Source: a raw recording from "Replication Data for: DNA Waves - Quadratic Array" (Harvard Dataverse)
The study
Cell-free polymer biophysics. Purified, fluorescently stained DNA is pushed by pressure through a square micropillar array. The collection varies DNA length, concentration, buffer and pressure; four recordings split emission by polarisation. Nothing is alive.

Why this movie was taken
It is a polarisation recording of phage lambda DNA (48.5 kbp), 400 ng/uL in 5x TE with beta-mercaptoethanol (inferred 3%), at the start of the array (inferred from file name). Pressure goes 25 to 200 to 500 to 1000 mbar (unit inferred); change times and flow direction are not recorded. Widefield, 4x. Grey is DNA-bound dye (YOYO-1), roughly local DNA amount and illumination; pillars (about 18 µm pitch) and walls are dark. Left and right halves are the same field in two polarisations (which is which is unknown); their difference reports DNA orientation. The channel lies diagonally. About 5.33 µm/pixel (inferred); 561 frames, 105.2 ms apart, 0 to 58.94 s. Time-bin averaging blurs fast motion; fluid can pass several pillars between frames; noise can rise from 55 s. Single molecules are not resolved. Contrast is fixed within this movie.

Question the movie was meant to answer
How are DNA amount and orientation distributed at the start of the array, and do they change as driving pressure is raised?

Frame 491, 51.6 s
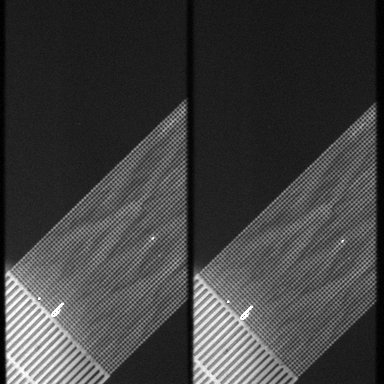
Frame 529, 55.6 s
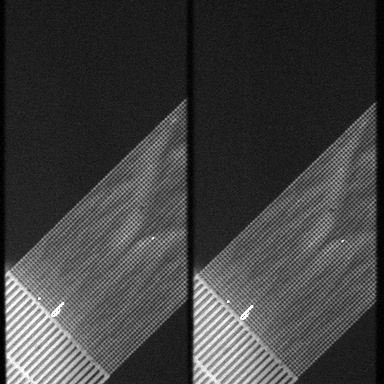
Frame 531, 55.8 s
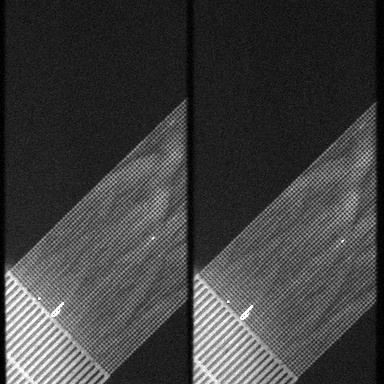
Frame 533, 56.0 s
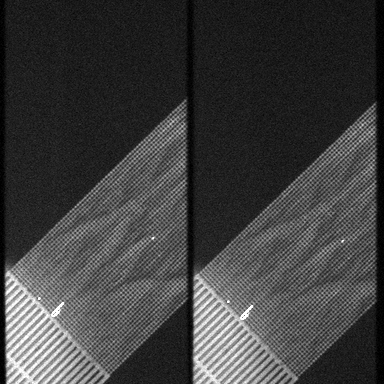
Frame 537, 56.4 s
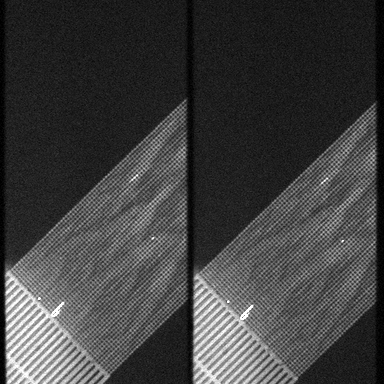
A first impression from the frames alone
The slant of a dense band predicts which polarisation it favours. Seen: in the notes' measurements, after 44.8 s bands tilted to one side of the channel axis are about 10% brighter in one polarisation and oppositely tilted bands in the other; the preference shrinks when a band splits into axial lanes at 56.4 s. Known: YOYO-1 emission depends on DNA direction. Inference: DNA amount and chain direction are coupled within each wave, with chains turned in opposite senses, perhaps by local sideways flow. Whether the chains lie along the band or across it is unknown. The absolute direction would separate stretching along a deflected stream from compression or buckling of a DNA network.

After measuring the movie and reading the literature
Tilted DNA bands carry oppositely turned molecules
When concentrated DNA is pushed hard through a forest of tiny pillars, dense slanted bands form in which the molecules are turned one way or the other depending on the slant; whether they point along the band or across it is not settled, though two drifting specks hint at across.

First the limits: the polarisers are unlabelled, tracers are few, and the source paper could not be opened, so the absolute direction of the chains and full novelty stay open.

At rest DNA fills the array evenly and neither polarisation is favoured. At the highest pressure slanted dense bands sweep through. After aligning the two images and removing the low-flow pattern, steep bands favour the right image and shallow ones the left, in 99 of 120 main-movie frames holding both kinds and in 193 of 193 mid-array wave frames. The mean difference is about 4 to 5%, graded with angle; 10% fits only strong bands.

It is not an alignment artefact: one-pixel shifts leave it intact and a self-ratio abolishes it. Frame averaging and resizing treat both halves alike. Nor is it brightness or shape alone: after the flow falls, shallow bands of matched density keep only about a tenth of it, although just two steep bands remained to test.

The rule is not universal. At the preceding pressure step only 4 of 36 frames fit; thin tilted lanes show a weaker opposite sign. They might be streamlines with chains along them, but that is untested.

Which way do the chains point? Pillars offer an internal compass. During fast flow the inlet-facing flank is left-bright on its left side and right-bright below. Fluid there should follow the wall while accelerating into the next gap, which makes left-bright mean near-vertical chains. Steep bands then hold near-horizontal chains, turned against their own tilt. The pattern is one-sided and near the resolution limit. Two bright specks agree without any polariser: of 26 streaks during waves, 2 changed lane, both towards horizontal inside steep, right-bright bands, against 0 of 18 streaks at 200 mbar. One ran along a lane, stepped about two lanes within one frame, then resumed its axial course. Two agreeing by chance is not rare (one in four), no shallow band was sampled, and overall streak tilt gave no consistent correlation. I give the across-band reading about 55%.

The phenomenon is known. The nearest paper opened, PMC10893274, reports waves with raised concentration and synchronized orientation, switching left and right; PMC10603618 reports mirror-image wave families and local flow differing from bulk. What is left is the sign and angle dependence for whole bands, its reversal at lower pressure, and a tentative across-band direction. Elastic instability and sideways flow as causes remain inferred.

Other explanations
1) Misregistration between halves: tested, fails. About 2%. Time-bin averaging and resizing act identically on both halves, so they blur but cannot create a tilt-signed difference; gamma changes size, not sign (the pillar pattern keeps its sign with or without gamma correction).
2) Different focus or astigmatism of the two light paths: would give the same ratio for any band of the same shape. Density-matched leftover shallow bands show about a tenth of the effect (+0.0018 against about +0.02), and simulated blur is far too small. But leftover bands may be smoother and only 2 steep ones exist. About 5%.
3) Chains lie along the band (stretching along a deflected stream that follows it): requires the pillar-flank assignment to be wrong and both tracers unrepresentative. About 30%.
4) Compressed or buckled DNA network, chains across the band without cross-band flow: same polarisation; does not predict lane changes. About 10%.
5) Extended DNA stuck at trailing edges of pillars (PMC10893274 caption) distorting the pillar-scale calibration: not excluded; counted within 3.

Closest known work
Nearest: PMC10893274 (opened; most results and captions read): same laboratory, DNA, dye, array type and polarisation readout. Same: waves with higher concentration and synchronized orientation; left/right switching. Left as new: the measured sign and angle dependence at band scale, its reversal at the lower pressure step, and the tentative across-band direction. PMC10603618 (opened in part): two mirror-image wave families with round pillars; local flow inside waves differs from bulk; no band-angle polarisation in the parts read. PMC9611613 (opened in part): waves at high concentration, molecules sometimes stretched perpendicular to flow; no band-angle relation in the parts read. PMC6368571 (not opened; abstract opening only): elastic waves between two obstacles.

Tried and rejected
First registration script returned nothing, redone. Whole-field correlation without band selection was weak in main (r about -0.13). In Fourier form the main-movie effect is also weak (coherence up to 0.25) though clear mid-array (up to 0.49). Automated streak tilt against polarisation: 0.57, -0.03, 0.05, -0.07, mostly axial lanes; no consistent support. Streaks at 200 mbar are all axial, uninformative. Second-order lattice amplitude ratios unstable, replaced by pillar-centred folding. A first lane-change search found none, missing the two known cases, so it counts for nothing; a corrected search recovered exactly those two. Its criterion was tuned to recover them. DOI lookup of the source failed.

